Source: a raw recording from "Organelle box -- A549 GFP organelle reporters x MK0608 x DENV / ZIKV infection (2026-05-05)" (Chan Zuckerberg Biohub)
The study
Live A549 human lung adenocarcinoma cells carry one GFP organelle marker and one mCherry virus reporter. Wells combine no infection, dengue or Zika virus with MK-0608, an inhibitor of viral genome replication, or its solvent DMSO.

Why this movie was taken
It is one of 16 fields from well E2, uninfected with DMSO, the vehicle control for the Zika-infected and MK-0608 wells. Fields may overlap and are not independent replicates. Top left: GFP-SEC61B (endoplasmic reticulum), a maximum projection that may not span the cells' whole depth. Top right: label-free phase, one plane. Bottom left: mCherry pAL17, a Zika translocation sensor; from general knowledge, such sensors are anchored in the endoplasmic reticulum and enter the nucleus once cut by the viral protease. Bottom right: merge, GFP green, mCherry magenta. Spinning-disk confocal, 0.353 µm per pixel; four frames at 0, 6, 12 and 18 h after the first. Fluorescence is reduced in size, with fixed contrast and gamma 0.7; the brightest parts can saturate. Bleaching, drift and focus are uncorrected. Cells can move, divide or detach unseen between frames.

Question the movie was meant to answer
Without virus or drug, how do the cells, the SEC61B marker and the sensor's location look over 18 h, and does anything change?

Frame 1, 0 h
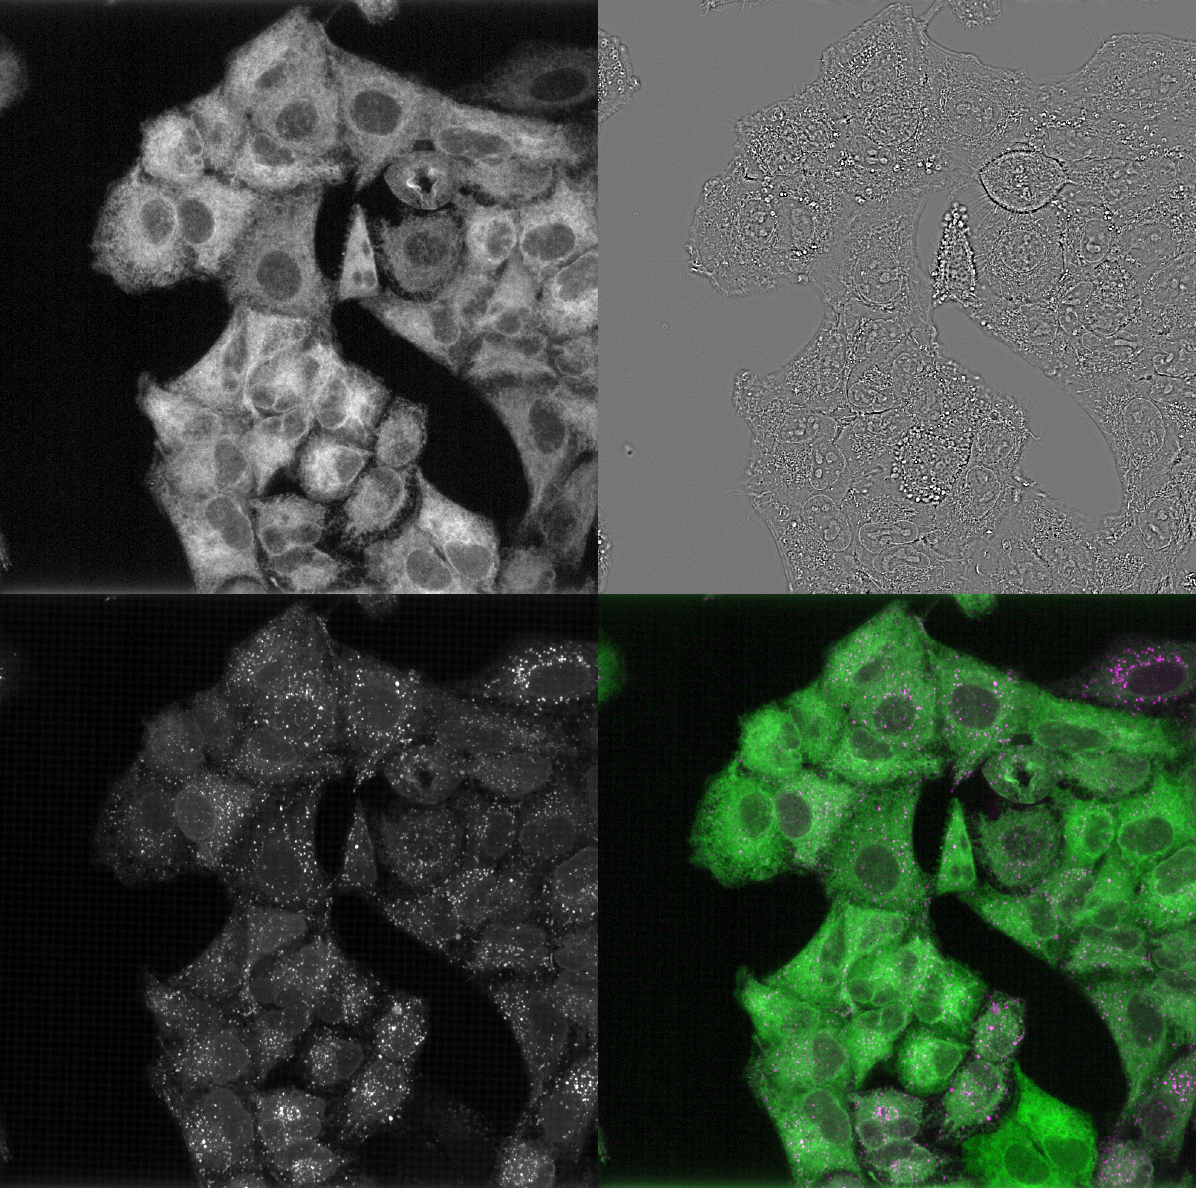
These A549 cells grow as a patchy epithelial sheet, with flat cells spreading at its free edges and smaller ones packed in its interior; about a third of the field is still bare. GFP-SEC61B, a subunit of the ER protein-import channel, reports the membrane network that flaviviruses are known to remodel into replication sites. The mCherry sensor should stay tethered to that ER until viral protease cuts it and its fragment enters the nucleus. With neither virus nor drug, this well asks how stable both readouts are by themselves.

At 0 h the ER looks ordinary: SEC61B fills the cytoplasm, rims many nuclei and leaves their interiors darker. The sensor does not simply match it. Beside a faint haze that also outlines some nuclei, it forms many puncta, often perinuclear, probably lysosomal or aggregated mCherry, though no marker tests this. Most nuclei also carry diffuse sensor signal, typically about three-quarters as strong as the nearby cytoplasm, so weak nuclear mCherry is part of the uninfected baseline, perhaps from free fragments or out-of-focus light.

The sheet is proliferating. One rounded cell, held by retraction fibres, has no nuclear outline; SEC61B and sensor are both shut out of a small central patch bordered by bright ER, as expected around mitotic chromosomes, since ER is known to be kept out of the spindle region (PMC9066052). Expression varies: one edge cell is rich in sensor puncta but poor in SEC61B, while a neighbouring pair elsewhere shows the reverse. A narrow, granular cell in the gap looks retracted, possibly stressed.

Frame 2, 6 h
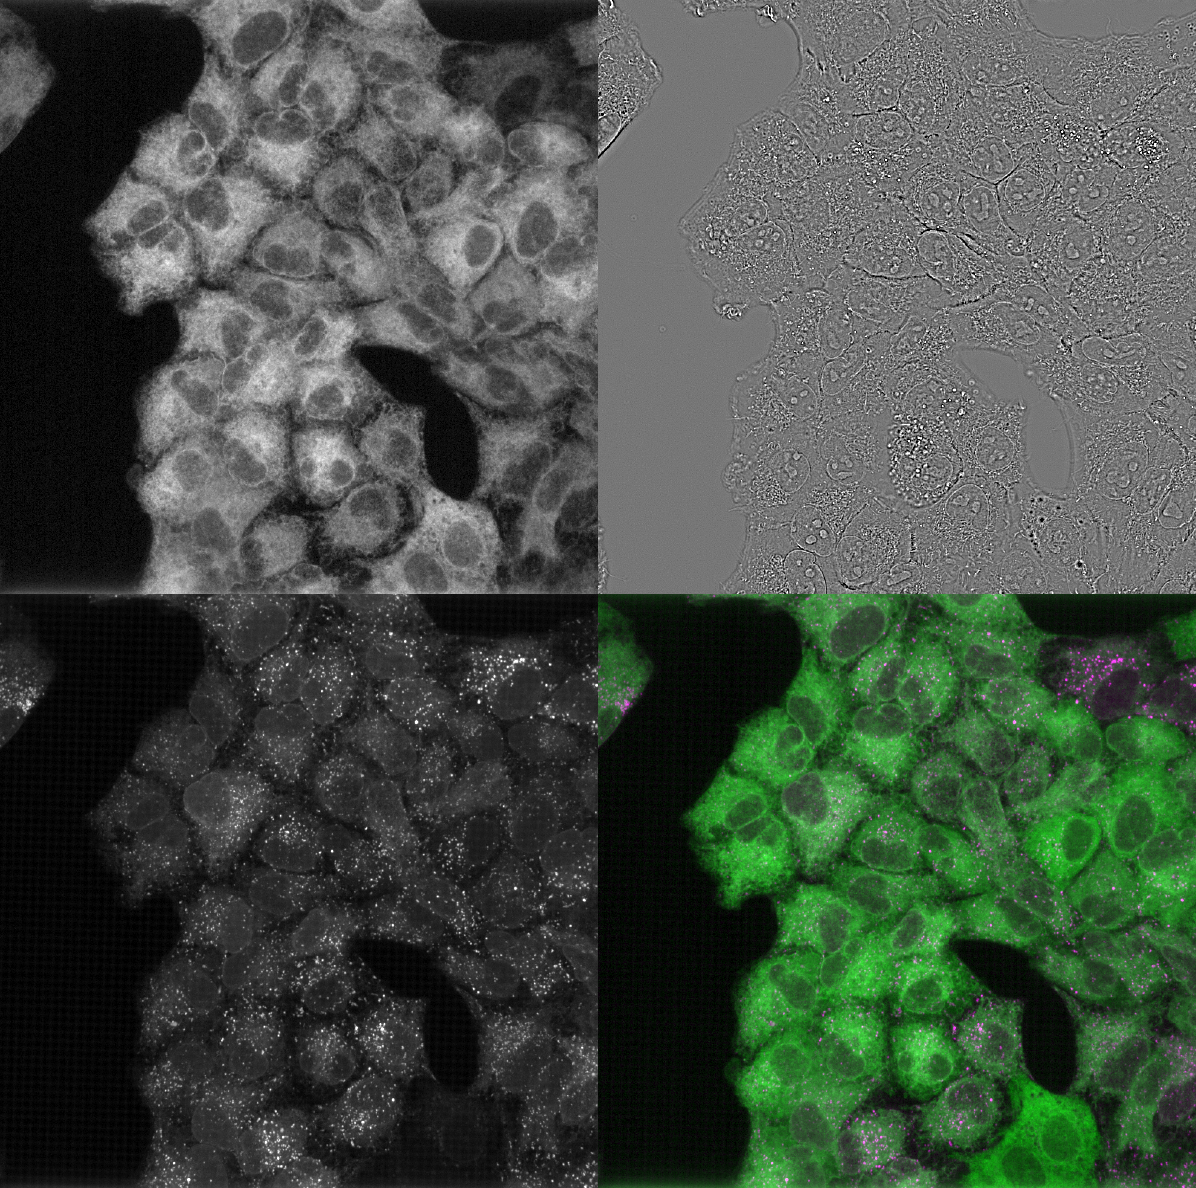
The uninfected sheet is closing its gaps: bare area falls from about 35% to 24% of the field as cells fill the upper part of the central gap, leaving a smaller oval opening, and the notch on the outer edge becomes shallower. Migration and spreading probably do most of this, since long-lived landmarks such as the SEC61B-rich, sensor-poor pair stay put. Division probably adds cells. The mitotic cell is gone, and small, closely packed cells with ordinary nuclei and nucleoli lie where it stood, so it has probably divided, though its daughters cannot be singled out. At the outer edge, two closely apposed nuclei now share SEC61B-rich, sensor-poor cytoplasm where one such nucleus lay, suggesting recent daughters, though a binucleate cell is possible. The retracted cell can no longer be identified, so its fate remains unknown.

Rearrangement has not visibly reorganised the ER, which still fills the cytoplasm and rims nuclei. The sensor remains punctate over haze, without a general shift into nuclei. What is probably the same sensor-bright edge cell keeps its diffuse nuclear signal, and the puncta-rich, SEC61B-poor type persists, so these look like lasting cell-to-cell differences rather than a progressive response.

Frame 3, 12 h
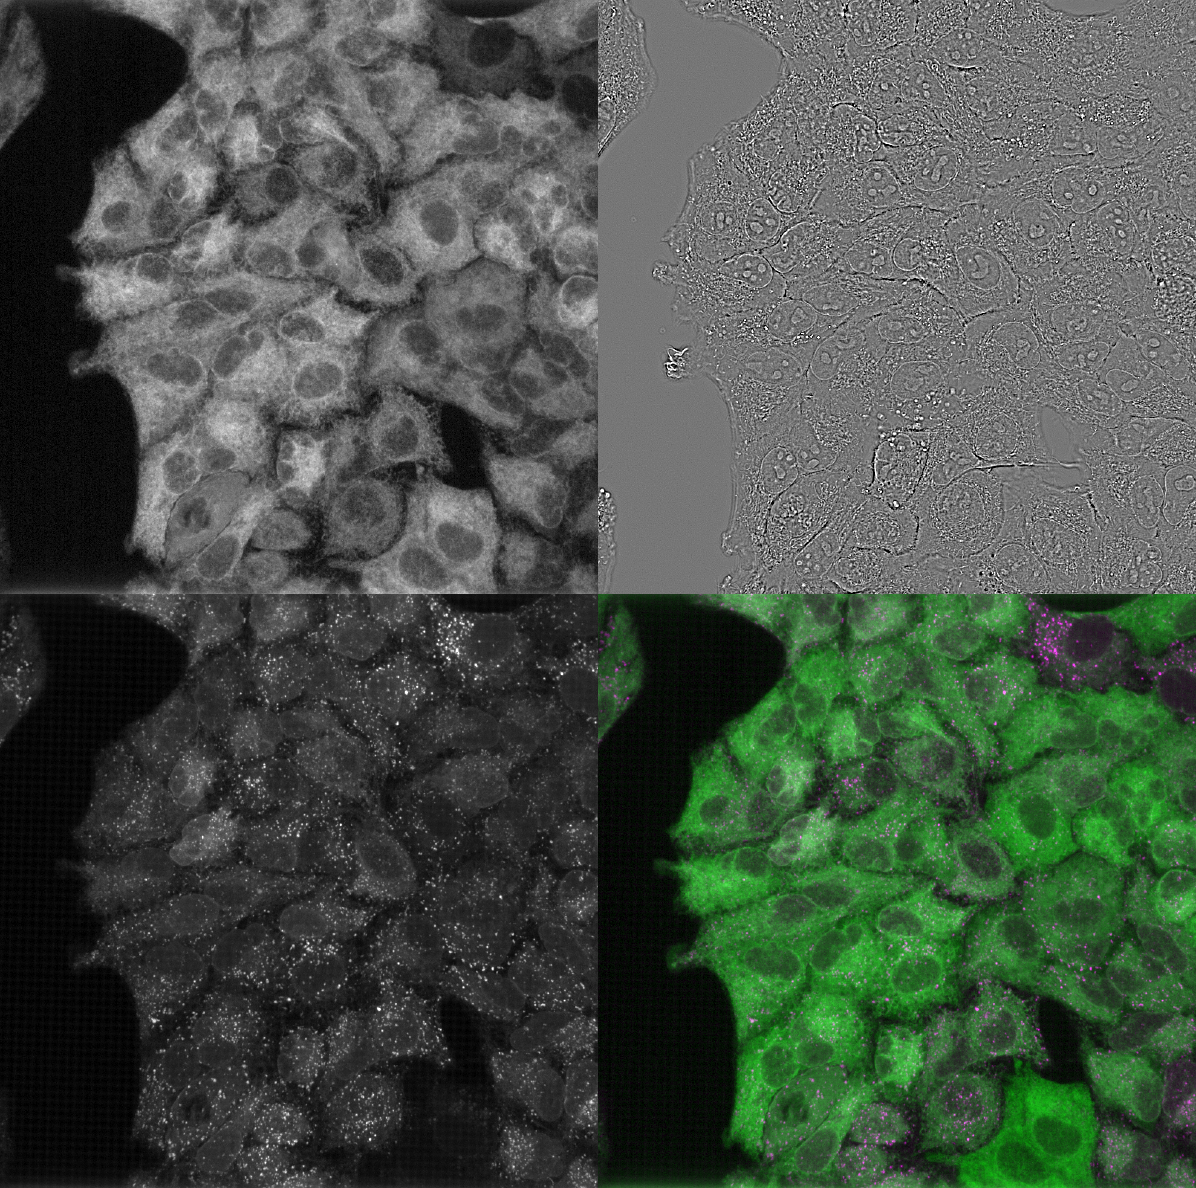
The uninfected sheet keeps sealing itself while its cells keep dividing. The central opening has shrunk from a long oval to a small slot, about a third of its 6 h area, the gap beside the puncta-rich cell at the upper edge is almost sealed, the bay facing the neighbouring island has narrowed, and elongated cells have spread across the outer notch. Many interior neighbours also seem to have changed places, so cells probably migrate within the sheet, while the SEC61B-rich, sensor-poor pair stays put.

Near the outer edge one large, smooth-bordered cell is in mitosis, probably prometaphase. Its nuclear rim and nucleoli are gone, its ER is spread evenly, and an irregular clump, presumably condensed chromosomes, excludes both SEC61B and sensor. Interphase nuclei, by contrast, keep their faint diffuse sensor signal. Where one sensor-bright edge cell lay, two compact cells now share raised diffuse sensor signal, perhaps daughters inheriting its expression level, though that division went unseen.

What is probably the vesicle-filled interior cell of 6 h is now smaller and sharply outlined, with refractile granules just beyond it, suggesting retraction or stress without drug or virus.

Elsewhere SEC61B still fills the cytoplasm and rims nuclei. The sensor stays punctate over haze, and no wider nuclear shift appears, as expected without viral protease.

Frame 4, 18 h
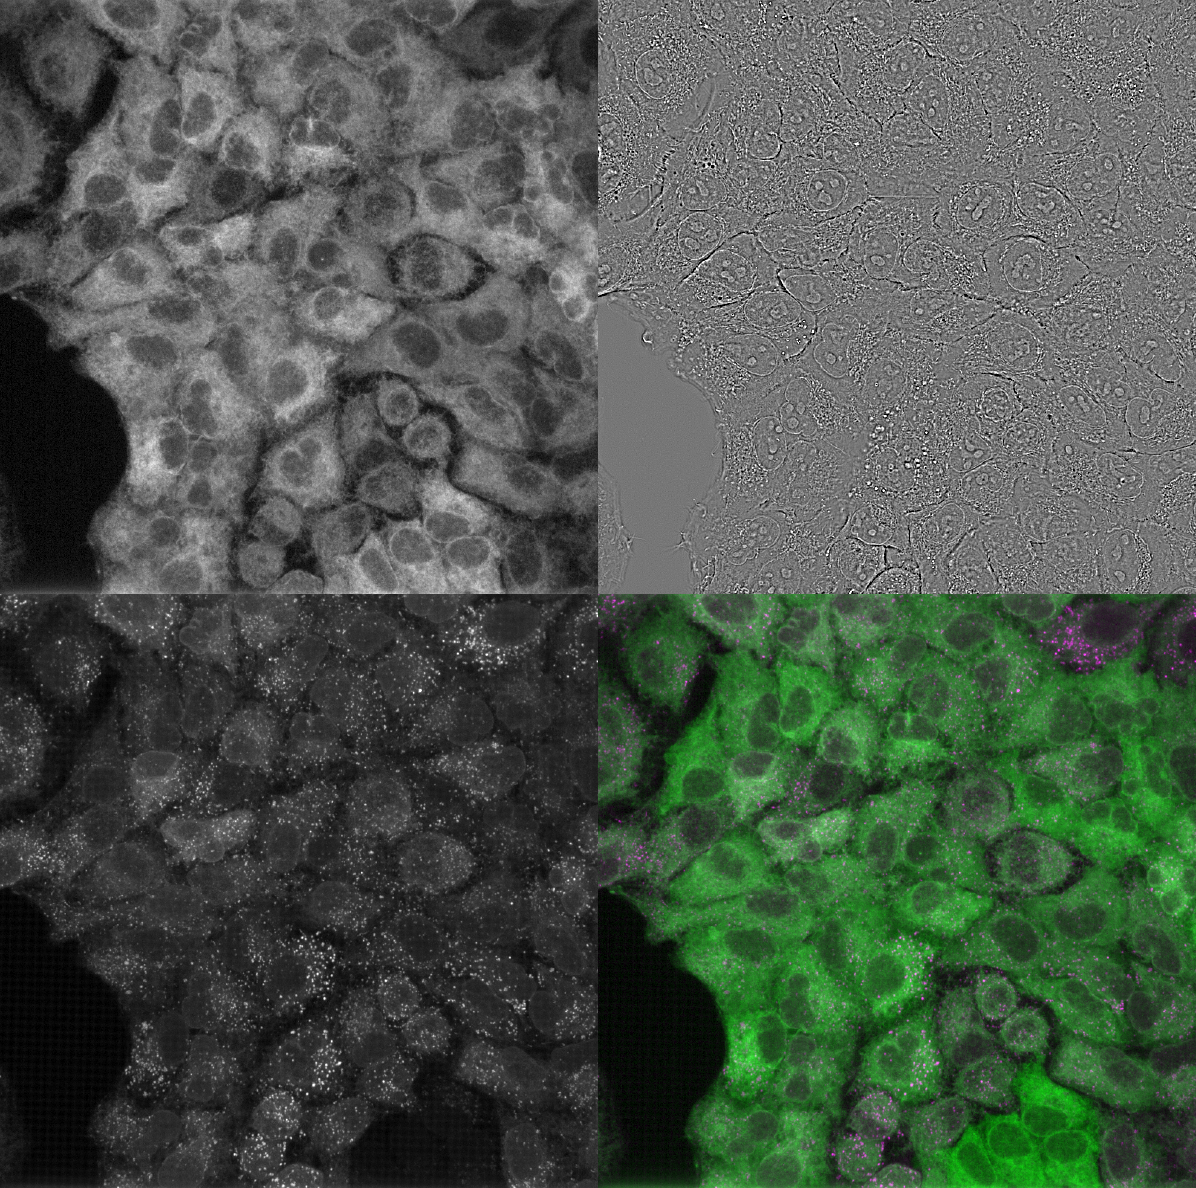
The uninfected sheet is now close to confluent, with only about 7% of the field bare: the central slot has closed, and cells from the facing island have met the outer edge across the upper bay, leaving a thin cleft there and an open lower bay. Proliferation probably helps. The mitotic figure of 12 h is gone, and small nuclei with rebuilt envelopes lie around its place, so that cell has probably divided, though its daughters cannot be singled out. The SEC61B-rich, sensor-poor patch now holds four nuclei where two lay, as expected if both cells divided and passed on their expression levels, although that division went unseen and similar cells could have entered from outside the field. Two small, round cells near the former slot may also be recent daughters.

The two cells with raised diffuse sensor signal keep it although neighbours now enclose them, so it does not depend on a free edge. Where the shrunken, granular cell lay, a spread cell with a two-lobed nucleus and ordinary ER sits among refractile granules. It is probably the same cell spread out again, but its identity is unproven.

SEC61B still fills the cytoplasm and rims nuclei. Sensor puncta are no larger than before and somewhat dimmer, which bleaching could explain, and there is no general nuclear shift. Over 18 h, then, tissue layout changes far more than either readout, and weak nuclear mCherry alone should not be scored as infection.

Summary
A549 cells form an epithelial sheet that spreads, rearranges and proliferates until little free space remains. Bare area falls from about 35% of the field at 0 h to 24%, 18% and 7%. By 6 h cells fill the upper central gap; by 12 h only a slot remains, and by 18 h that slot has closed and a facing island has met the sheet across the upper bay, leaving a lower bay open. Migration and spreading probably do most of this. Division adds to it: one rounded cell is in mitosis at 0 h and another, probably in prometaphase, at 12 h, each gone by the next frame. The SEC61B-rich, sensor-poor patch holds two nuclei through 12 h and four at 18 h, though its own divisions went unseen.

Meanwhile the ER, reported by SEC61B, fills the cytoplasm and rims nuclei in interphase cells throughout; only the mitotic cells lose that rim, their chromosome region excluding both ER and sensor. The sensor remains cytoplasmic puncta over a faint haze, with weak diffuse signal in most nuclei from the start. Without viral protease, no cue for its release is expected, and no general nuclear shift appears. One vesicle-filled cell shrank by 12 h and probably spread again by 18 h, though its identity is unproven.

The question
The movie answers it clearly at tissue and cell level for this field, and partly for finer detail. All four frames show ER-like SEC61B and a mostly punctate, cytoplasmic sensor; in sampled interphase nuclei the diffuse sensor signal stays near three-quarters of the nearby cytoplasm. In a Zika-infected field of the same experiment, by contrast, many nuclei become several times brighter than their cytoplasm by 18 h and SEC61B gathers into bright masses beside them. What changes here is density, neighbour arrangement and gap size, most clearly between 0 and 6 h and again by 18 h. Puncta do not enlarge, but the brightest lose roughly 30% of their peak signal, as in another field of this well, so bleaching may contribute. Subtle ER remodelling and brief nuclear entry cannot be excluded, given six-hour gaps, reduced-size projections and uncorrected bleaching and focus. One field cannot represent the well, and drug effects need the other wells.

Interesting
First, the ratio of SEC61B to sensor seems heritable. The sensor-poor patch keeps its character as its nuclei double, and a sensor-poor cell could hide infection as a false negative. I am fairly confident of the persistence, less of the lineage, because the patch touches the field's border. Imaging every 10 minutes with a nuclear marker, then staining infected cells for viral protein, would test both.

Second, sensor puncta do not match the SEC61B network and are especially dense in a SEC61B-poor cell that starts at the sheet's edge and stays puncta-rich once enclosed. They may be lysosomes holding mCherry, which resists acid quenching and can be released from its fusion partner there (PMC3931630), or aggregates. The mismatch is clear, its cause a guess; LAMP1 staining, LysoTracker and blotting for mCherry fragments would separate these.

Third, some cells in every frame seem to contain lobed or several small nuclei, so this is a feature of the uninfected cells rather than a late change. Faulty mitosis might cause it, and it would complicate nuclear scoring. Confidence in the cause is low, because vacuoles also exclude SEC61B. DNA and lamin staining with three-dimensional imaging would decide.

